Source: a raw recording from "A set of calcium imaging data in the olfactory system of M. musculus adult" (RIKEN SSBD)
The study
The authors use in vivo two-photon GCaMP imaging at several levels of the adult mouse olfactory system (sensory neurons, their glomerular axon terminals, mitral/tufted cells) to compare activity during nasal airflow and during odors at several dilutions.

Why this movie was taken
It is one trial of many, not chosen for what it shows. A living, tracheotomized mouse expresses GCaMP3 (brighter when calcium rises) in mitral/tufted cells; the signal is probably from dendrites in glomeruli (inferred). The odor, labelled "Hex" (hexanoic acid or hexanal, 1:100), lasts 12 s; onset near 55 s is inferred from signal timing in sampled trials, not recorded. Artificial sniffing is about one cycle per 0.6 s (inferred). Both panels show the same 342 x 24 µm strip. Top: fluorescence (gray), lightly smoothed. Bottom: dF/F against the mean of 48-53 s, blurred 4 µm: black no change, red +30%, yellow +80%, white +150% or more, blue -25%, cyan -50%. Each of 281 frames averages 3 scans, 0.100 s apart, covering 48.0-75.9 s of an 81 s recording. Motion and bleaching are uncorrected; detector offset is not subtracted.

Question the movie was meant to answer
Does mitral/tufted calcium signal change around the odor period, and if so where along the strip, when and in which direction?

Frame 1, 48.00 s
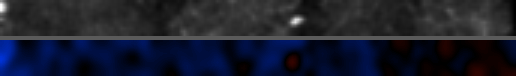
Mitral and tufted cells, the output neurons of the olfactory bulb, are near their pre-odor resting activity here. Each typically sends a primary dendrite into one glomerulus, where its tuft receives glutamate from sensory axons that share one odorant receptor. Periglomerular and short-axon cells can inhibit that input and the tufts, while granule cells inhibit the lateral dendrites deeper down, so an odor can raise or lower output. Nasal airflow alone can also drive the pathway, because sensory neurons respond to mechanical as well as chemical stimulation. In this tracheotomized mouse the experimenter sets the airflow, and the trial asks how "Hex" changes output on top of that rhythm.

GCaMP3 gives a dim, mottled neuropil, probably interwoven dendritic tufts, with darker gaps that may separate glomeruli or mark vessels. Two compact bright spots could be cell bodies, thick dendrites or autofluorescent material; brightness alone does not show that they are active. Calcium signal sits slightly below the baseline mean along most of the strip and slightly above it toward one end. That weak unevenness could reflect sniff phase, spontaneous firing, noise or brain motion, and a single frame cannot separate these. No glomerulus-sized region is strongly excited or suppressed.

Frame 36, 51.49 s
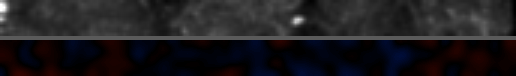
Mitral/tufted cells already follow the airflow rhythm at rest, before the inferred odor onset. Their GCaMP3 signal rises and falls about every 0.6 s, the inferred sniff period. The tuft neuropil between the broad dark gap and the central bright spot swings most, from about 8% below to 5-10% above baseline. The other zones keep nearly the same beat at half that size or less, and the far-end tufts barely take part. The strong zone ends at the darker tissue on either side, as it might if these dendrites fill one glomerulus sharing sensory input and local inhibition; that boundary is a guess.

Mechanosensory drive is a likely cause: in other work airflow alone activates about half of glomeruli, with strengths that differ between them (PMC13116878). The lateral position of the tissue does not follow the beat, and the unequal amplitudes argue against a global brightness change. A small rhythmic shift in depth remains possible.

At 51.49 s the middle tufts are on the falling limb of a pulse, close to baseline. The weak elevation toward the far end at 48.00 s came and went, so it was not a sustained response.

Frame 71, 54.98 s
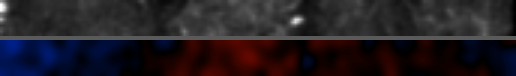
Mitral/tufted activity keeps pulsing weakly with the airflow, and no odor response is clear by 54.98 s. The tufts between the broad dark gap and the central bright spot peak at 11% above baseline at 54.88 s and are already falling, to about 6%, by 54.98 s. This pulse takes its place in the 0.6 s series that ran throughout the preceding seconds, with troughs near 53.98 and 54.58 s, and it is no larger than the pulse at 51.29 s. Airflow-driven input explains it without any odor; only a change in size or persistence over later sniffs would favor odor drive.

The neuropil beside the bright structure at the near end has stayed mostly a few percent below baseline since about 52 s. The bright structure itself dimmed by about 10% at the same time as the tissue slid sideways by a few tenths of a micrometer, so displacement or slow drift explains this low signal better than inhibition. It also began before the inferred odor onset. The far-end tufts rose by only about 5% between 54.1 and 54.4 s and have returned to baseline.

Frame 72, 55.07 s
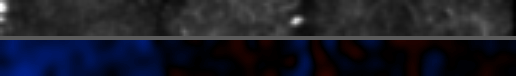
Mitral/tufted output still shows no clear odor response. The tufts between the broad dark gap and the central bright spot finish the falling limb of their airflow-paced pulse, from 11% above baseline at 54.88 s through 6% to about zero at 55.07 s. GCaMP3 releases calcium with a half-time of about 0.13 s at body temperature (PMC4630588), so calcium clearance can account for most of so small and quick a fall, although local inhibition or a slight change in depth may help. Glutamate release probably rises and ebbs once per sniff here even in odor-free air.

The near-end neuropil stays about 5-7% below baseline, and the low signal fills that side evenly, ending near the broad dark gap. If the gap separates glomeruli, those tufts may share reduced input or local inhibition. Slow sideways drift is more likely, and the low signal predates inferred odor onset, so only a deeper, lasting drop would suggest odor-evoked suppression.

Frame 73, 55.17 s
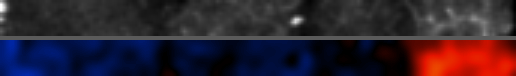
Mitral/tufted tufts at the far end switch on together: within 0.1 s, their GCaMP3 signal jumps from near baseline to roughly 30-40% above it, far beyond the earlier flicker. Fine branches brighten in place while the central bright spot stays put, so calcium entry explains this better than tissue movement. Probably one sniff has delivered odor to sensory neurons whose axons converge here. Their glutamate would depolarize the tufts, letting calcium in through NMDA receptors and voltage-gated channels, with dendritic excitation helping to synchronize the rise.

The response stops abruptly at a border within the neuropil, as expected if these tufts fill one glomerulus with its own receptor input; the strip's end cuts off its full width. The timing fits odor onset, but that onset was itself inferred from such signals, so repetition over later sniffs matters. Slightly low signal elsewhere, including the middle zone, remains within earlier fluctuations and does not yet show lateral inhibition.

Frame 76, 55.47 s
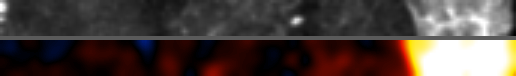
The far-end mitral/tufted tufts drive their calcium steeply upward: GCaMP3 passes roughly 100% above baseline by 55.27 s and 150% in about half the zone by 55.37 s, then climbs more slowly to its first crest by 55.47 s. This fast-then-slowing rise fits a burst of sensory input within about one sniff. Ebbing glutamate release, local inhibition or GCaMP3's own lag could cause the slowing.

The active tissue's curved edge sharpens without advancing, and thick branches brighten together with the finer neuropil between them. That supports a single glomerulus whose tufts share sensory input, perhaps synchronized by dendritic glutamate and gap junctions; calcium or glutamate is not visibly spreading into the neighbor.

The odor probably reaches a second target as well. A thin, straight dendrite crossing the middle zone lights up at 55.27 s, reaching about 10-13% above baseline while the neuropil around it is still slightly below. It may belong to an odor-excited cell that only passes through this zone. Elsewhere, signal moves from slightly below to slightly above baseline. That shift is no larger than the airflow-paced swings before the odor, so it gives no evidence of odor-evoked inhibition or excitation in those tufts so far.

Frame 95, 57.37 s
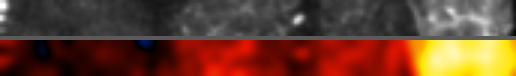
The far-end mitral/tufted tufts now follow a pulsed rhythm on top of sustained excitation. Their GCaMP3 signal falls and recovers about every 0.6 s, matching the inferred sniff cycle, but the peaks drop from about 165-170% above baseline in the first two pulses, at 55.47 and 55.97 s, to about 140% at 56.67 s and 110-120% around 57.3 s. Each sniff probably renews glutamate release before the calcium signal has decayed, while receptor adaptation, presynaptic inhibition or periglomerular inhibition trims the later pulses. Repetition supports odor drive over a single chance burst.

The neighboring tufts, between the bright spot and the active glomerulus, begin their own weak pulses: about 12-13% at first, then about 20% at 57.37 s, each cresting 0.1-0.3 s after the far-end peak. Such a delay argues against scattered light.

The middle tufts keep their pre-odor airflow rhythm, dipping below baseline at 55.77 and 56.37 s, while its level climbs until a peak of about 20% at 57.37 s. This suggests weak input building on an existing beat. The thin dendrite crossing them stands out in each cycle, up to about 35%, and peaks slightly before the neuropil around it. The near end changes little.

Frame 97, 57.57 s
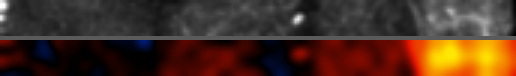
The far-end mitral/tufted tufts are in the trough between sniff-driven pulses. Within 0.2 s their GCaMP3 signal falls smoothly from about 110% to roughly 65-80% above baseline, and the thick branches dim in place with the neuropil around them. Glutamate release has probably ebbed while pumps and exchangers clear dendritic calcium, perhaps helped by periglomerular inhibition. GCaMP3 releases calcium with a half-time near 0.13 s at body temperature (PMC4630588), so it can follow such a fall, blunted. The signal stays well above rest, probably because the next sniff arrives before calcium and indicator have recovered.

The middle tufts fall from about 20% to 7%, dipping slightly below baseline beside the bright spot. That proportionally larger loss argues against their signal being light scattered from the active glomerulus, and it matches the airflow-paced swing they showed before the odor. The neighboring tufts beyond the spot fall more slowly, from about 22% to 13%, because they crested after the far end. The spot dims too, though less clearly. The near end barely changes.

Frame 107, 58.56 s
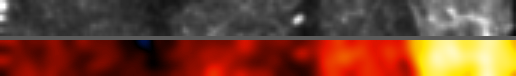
The far-end mitral/tufted tufts repeat nearly equal pulses: their GCaMP3 signal climbs to about 130% above baseline at 57.86 s, falls to about 70% at 58.16 s, and returns to about 130% at 58.46 s. Each trough is about as deep as the one at 57.57 s, so successive pulses are not piling up. Renewed sensory input and calcium clearance appear roughly balanced for the moment, at peaks still well below the first two.

The tufts between the bright spot and this glomerulus are faintest around 57.77 s, just as their neighbor surges, then peak at 58.06 s and again, higher, at 58.56 s, near 35%. They crest 0.1-0.2 s after the far end both times. This argues against scattered light and fits a second glomerulus recruited later in the sniff, perhaps through lower-affinity receptors.

A thin dendrite in the middle zone is brightest at 57.77-57.86 s, near 34%, and fades as these neighboring tufts peak. Its crest is close to the far end's and earlier than the neuropil around it, so it probably carries odor-driven input of its own. The bright spot changes shape at 58.06 s, so some focal movement also occurs. The near end's slight rise at 58.56 s is too brief to call a response.

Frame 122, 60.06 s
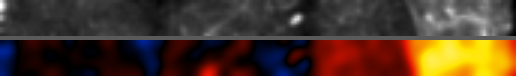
The far-end mitral/tufted tufts hold a sustained, sniff-paced response. Their GCaMP3 signal drops to roughly 60-70% above baseline at 58.76, 59.36 and 59.96 s and returns to about 115-120% between troughs, so each sniff probably renews sensory glutamate release before dendritic calcium has cleared. These peaks are about a third lower than the first two, near 170%. Receptor adaptation or growing inhibition has therefore probably trimmed the response, mostly in its first two seconds; bleaching may add to the decline.

The neighboring tufts stay about 15-35% above baseline throughout. They peak at 59.26 and 59.76 s, 0.1-0.2 s after far-end peaks at 59.06 and 59.66 s, so they keep trailing within the sniff. They are probably a weakly driven glomerulus, with later recruitment still the simplest reading.

The middle tufts swing as widely as they did before the odor but around a level now about 10% above baseline. The thin dendrite through them stays brighter than its surroundings. By 60.06 s these tufts are in a trough near baseline, slightly below it beside the bright spot, and the near end is low too. Such a dip belongs to the airflow rhythm and does not establish lateral inhibition.

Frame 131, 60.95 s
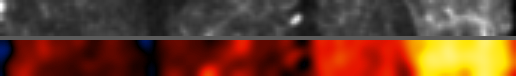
The mitral/tufted population splits into two timings within each sniff. The far-end tufts surge first: their GCaMP3 signal peaks at about 113% at 60.26 s, falls to roughly 60% above baseline at 60.56 s, then jumps back above 100% by 60.85 s, while the neighboring tufts are only on their way up. Those neighbors reach their own maxima, about 25-30%, at 60.46 and 60.95 s. The lag of 0.1-0.2 s repeats cycle after cycle, as expected if a weakly tuned glomerulus takes longer to reach threshold.

The middle and near-end tufts pulse between these two times, close behind the far end. The middle swings are no larger than before the odor, so airflow-driven input reaching several glomeruli explains most of them. A thin dendrite crossing the middle zone is crisp at 60.16 and 60.75 s, near 35%, when the neuropil around it is still low, and diffuse at 60.36 s, when that neuropil brightens over it. It rises with the far end, so it may belong to a strongly odor-driven cell.

The dip beside the bright spot reverses each cycle, so it is not lasting suppression. The far-end response declines only slightly here, consistent with continued odor drive.

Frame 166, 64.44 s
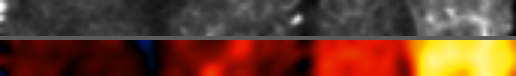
The neighboring mitral/tufted tufts, between the bright spot and the far-end glomerulus, briefly strengthen. Their GCaMP3 signal pulses to just over 50% above baseline at 61.65 and 62.25 s, their highest so far, then peaks at about 40% near 62.75 s and 33-38% afterwards, with troughs near 20%. The whole zone rises within fixed borders while the far-end pulses do not grow, so scattered light or a general focal shift explains it poorly. Sensory input probably crossed threshold in more of these cells for a few sniffs before adaptation or periglomerular inhibition trimmed it.

The far-end tufts keep pulsing between about 45-60% and 90-115%, but their peaks sag from about 115% at 61.45 s to 90% at 63.25 s, then partly recover to about 105%. Odor drive persists while adaptation, inhibition or some bleaching slowly weakens the response.

The middle tufts still pulse with the airflow, around a level that has crept up to about 12-15% above baseline, which suggests weak odor input added to the beat. Their two brightest patches lie along the thin dendrite that became visible with the odor. The near end only flickers slightly above baseline, with no sustained suppression.

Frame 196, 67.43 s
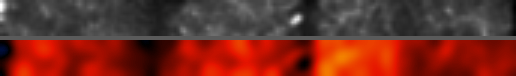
The strongly driven far-end glomerulus has lost its input: its mitral/tufted tufts still swing between about 40-55% and 80-97% above baseline, with a last pulse at 66.83 s, then their GCaMP3 signal falls without interruption to about 20% by 67.43 s, well below any trough since the response began. Thick branches and neuropil dim together. The drop comes about 12 s after the response started, fitting odor offset, and it arrives where the next pulse was due. Sensory glutamate release has probably stopped while calcium is cleared; inhibition may speed the fall. The thin dendrite in the middle zone also loses its brightness from 67.03 s, falling to about 10% before the surrounding neuropil lifts again. This ties it to the same odor drive.

The neighboring tufts instead hold about 40%, perhaps from lingering odor or slower decay. Their continued signal confirms that it was not scatter from the far end.

The middle and near-end tufts reach about 25%, on the rising limb of an airflow-paced pulse. The near end had already pulsed to about 20% at 65.74 and 66.93 s, before the collapse, so loss of lateral inhibition from the far end did not start its stronger pulses. Whether both zones now stay higher will show if odor offset adds anything.

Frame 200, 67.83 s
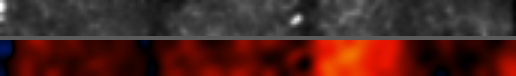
The far-end mitral/tufted tufts finish shutting off: their GCaMP3 signal sinks from about 20% above baseline to about 4% by 67.83 s, with no new pulse. That supports loss of odor input, and the thick branches remain visible at resting brightness, so the tufts have not simply left the focal plane. There is no clear undershoot that would indicate strong post-odor inhibition. A small rise at the very edge of the strip could be displacement.

The neighboring tufts stay near 40% and begin to slip only at the end, to about 35%, brightest along the same thick branch. Their cells probably still receive lingering odor-driven input, or they sustain the response through prolonged dendritic depolarization.

The middle and near-end tufts peak at 67.53 s at about 30% and 24%, the strongest middle pulse so far, then drop to roughly 10% by 67.83 s. They keep the 0.6 s airflow beat, and this low point is a trough of it. Their stronger pulse coincides with odor offset, so a change in airflow, an off-response or release from inhibition could contribute. The thin middle dendrite no longer stands out from the neuropil, as expected if its odor drive has ended.

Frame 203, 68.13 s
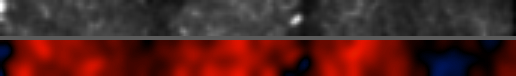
The neighboring mitral/tufted tufts now lose their drive too, nearly 1 s after the far-end glomerulus began to fall. Their GCaMP3 signal falls steadily from about 35% to 20% above baseline within 0.3 s, lasting longest around the thick branch. The pace fits calcium clearance and indicator decay with reduced input, so lingering odor or prolonged depolarization carried these cells one to two sniffs beyond the far end. They remain clearly above rest.

The middle tufts meanwhile climb from about 11% to 24% by 68.03 s and the near end follows to about 17%, roughly 0.6 s after their last peak. This is the airflow beat they already showed before the odor, outliving the strong odor response. The neighbors fall as the others rise, unlike their pulses during the odor, which suggests their own input has ebbed.

Part of the far-end zone slips slightly below baseline, by a few percent. Post-odor inhibition or reduced resting input is possible, but so are bleaching and slight displacement; only persistence over later sniffs would favor suppression.

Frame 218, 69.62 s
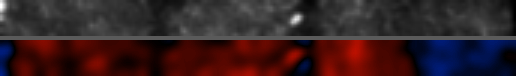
The far-end mitral/tufted tufts, the most strongly driven during the odor, now settle below their pre-odor level. Their GCaMP3 signal is about 3% under baseline at 68.33 s and sinks gradually to about 7%, with patches near 10%, across most of the zone by 69.62 s. This lasts more than two sniffs, stops at the old response border, and shows no trace of the sniff beat. Post-odor suppression is therefore plausible: periglomerular or presynaptic inhibition, afterhyperpolarization or adapted sensory input could cause it. Bleaching, perhaps greater where the indicator had been brightest, remains possible.

The neighboring tufts slow their decline and hold about 13-20% above baseline. Weak residual drive probably slows their recovery.

The middle and near-end tufts pulse together near the sniff rate, with middle peaks of about 23-26% at 68.63 and 69.32 s and near-end peaks of about 18% and 26% close behind. Even averaged over each sniff, the two zones stay about 15% above baseline, and the dark gap between them is raised by a few percent. An off-response, release from inhibition or changed airflow could lift them; so could blood-flow change or a slight shift in depth, given that the gap rises too.

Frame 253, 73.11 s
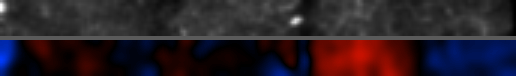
The two odor-responsive glomeruli now hold opposite after-states. The far-end mitral/tufted tufts stay about 8% below their pre-odor GCaMP3 level through 73.11 s, almost six seconds after offset, and the deficit still ends at the old response border. They have also lost the small airflow beat they showed before the odor, while the other zones keep theirs. Bleaching alone would shrink that beat only slightly, so reduced resting drive from lasting inhibition, afterhyperpolarization or adapted sensory input is the better explanation, although bleaching may add to the deficit.

The neighboring tufts dip to roughly 7-10% above baseline near 70.3 s, then pulse up to about 16-19% in later sniffs, including 73.11 s. Lingering odor, continuing airflow drive or prolonged dendritic depolarization could sustain them, although slow tissue drift remains possible.

The middle tufts keep their airflow pulses, about 20% at 71.12 s and 8-13% later, as their average level falls back toward baseline. The near end drops sharply to baseline by about 70.3 s. The bright near-end structure dims and the tissue slides slightly sideways at that moment, so displacement is likelier there than inhibition.

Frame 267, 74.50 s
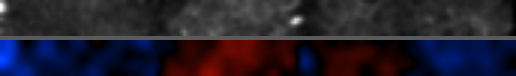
The middle mitral/tufted tufts go on pulsing with the airflow about 7 s after the inferred odor offset. Their GCaMP3 signal peaks at about 9% at 73.51 s and 16% at 74.11 s, returning close to baseline between and again near 74.40 s, and it fills the zone from the broad dark gap to the bright spot at each larger peak. This is the beat and size seen before the odor, so airflow drive explains it better than a late odor response or a spontaneous burst. The near-end tufts pulse with them at 73.51 s but then stay slightly below baseline through the middle zone's peak at 74.11 s. The two zones thus separate at the gap, which supports glomeruli with distinct inputs over uniform movement.

The neighboring tufts swing from about 17% to 5% and back to 19% at 73.71 s and 14% at 74.11 s, then fade to about 4-5% by 74.50 s. They still pulse later in the cycle than the middle tufts, and their residual drive may be ending. The far end stays about 8% low, still without a beat and without recovery.

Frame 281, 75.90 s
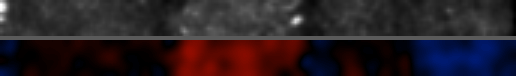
The middle mitral/tufted tufts keep the rhythm of the sniffs to the end: their GCaMP3 signal reaches about 12-14% above baseline at 74.70, 75.30 and 75.90 s, with troughs close to baseline at 75.00 and 75.60 s. The spacing and size match the beat before the odor, so airflow-paced input has probably driven it throughout, with room for slight movement in depth.

The neighboring tufts stay only about 5-8% above baseline, even through the middle zone's 75.00 s trough, and are close to baseline by 75.90 s. Their residual drive appears to be ending.

The far-end tufts stay about 8-9% low over 8 s after inferred offset, without joining the rhythm. Lasting inhibition or adapted input fits this silence better than bleaching alone, which should dim the tufts but leave most of their small resting beat.

The deficit beside the near-end bright structure vanishes by 75.70 s as that structure brightens and the tissue slides back, which supports displacement rather than inhibition.

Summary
Mitral/tufted cells relay receptor-sorted input out of the olfactory bulb: sensory axons release glutamate onto their glomerular tufts, and local interneurons limit the response. Before 55 s, the tufts already pulsed weakly about every 0.6 s, the inferred sniff period, most clearly in the middle zone (about 6% either way). At 55.17 s the far-end tufts switched on together, reaching about 170% above baseline within the first two sniffs. Their sharp, stationary border suggests one glomerulus. They pulsed with each sniff, but their peaks declined to about 80-95% by 66 s, as adaptation, inhibition or some bleaching would cause. Neighboring tufts built a weaker response, with peaks up to about 54%, that trailed the far end by about 0.16 s in each cycle. A thin dendrite crossing the middle zone also lit up from 55.27 s. After a last pulse at 66.83 s the far-end signal collapsed, probably because odor input ended, and the thin dendrite faded with it. The neighbors held on for nearly 1 s longer, then kept a weak elevation, fading near baseline by 75.90 s. The far end sank to about 8% below baseline and lost its resting beat. The middle zone kept the beat throughout, around a level that rose to about 15% late in the odor, near 20% just after it, and then fell.

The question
Yes: mitral/tufted calcium changes around the odor period, mainly upward and in specific places. The far-end zone rises strongly (55.17-55.47 s), stays raised with shrinking pulses (60.06 s) and shuts off by 67.43-67.83 s. The neighboring zone rises moderately (60.06 s) and outlasts it (68.13 s). The middle zone gains a weak slow rise, largest around odor offset, and the near end rises briefly after offset (67.4-70 s). No zone shows lasting suppression during the odor. The far end is low afterward (69.62-75.90 s). Three sister trials with the same odor label show far-end onset and offset within 0.1 s of these times, the same decline and the same after-states. This makes a chance burst very unlikely, but stimulus timing was not recorded, and a trial with airflow alone would still be needed to prove that the odor caused the response.

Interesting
1. The neighboring tufts follow the far-end tufts by about 0.16 s in each sniff, and by nearly the same delay in the sister trials checked for it. Weaker receptor affinity could delay their recruitment and encode odor identity in time; glutamate input in other work also differs in latency between glomeruli (PMC8059884). I am fairly confident of the lag and unsure of its cause. Test with recorded airflow, faster imaging and several odor dilutions.

2. After offset, the far-end tufts stay low and lose the small airflow beat they had before, while every other zone keeps its beat. Bleaching alone should only dim them, and their resting brightness relative to the middle zone shows no progressive fall across the four trials. Lasting inhibition, afterhyperpolarization or adapted input is more likely. Confidence is moderate. Test with longer recordings, no-odor bleaching controls, axon-terminal imaging and GABA receptor blockers.

3. A thin dendrite in the middle zone brightens with the odor, peaks slightly before the neuropil around it, and fades at offset, also in two sister trials. It may belong to a cell driven by another glomerulus, passing through tufts that mainly follow airflow. Confidence is high that it brightens, low about its origin. Test by tracing it in depth and by changing or stopping clean airflow while tracking movement.

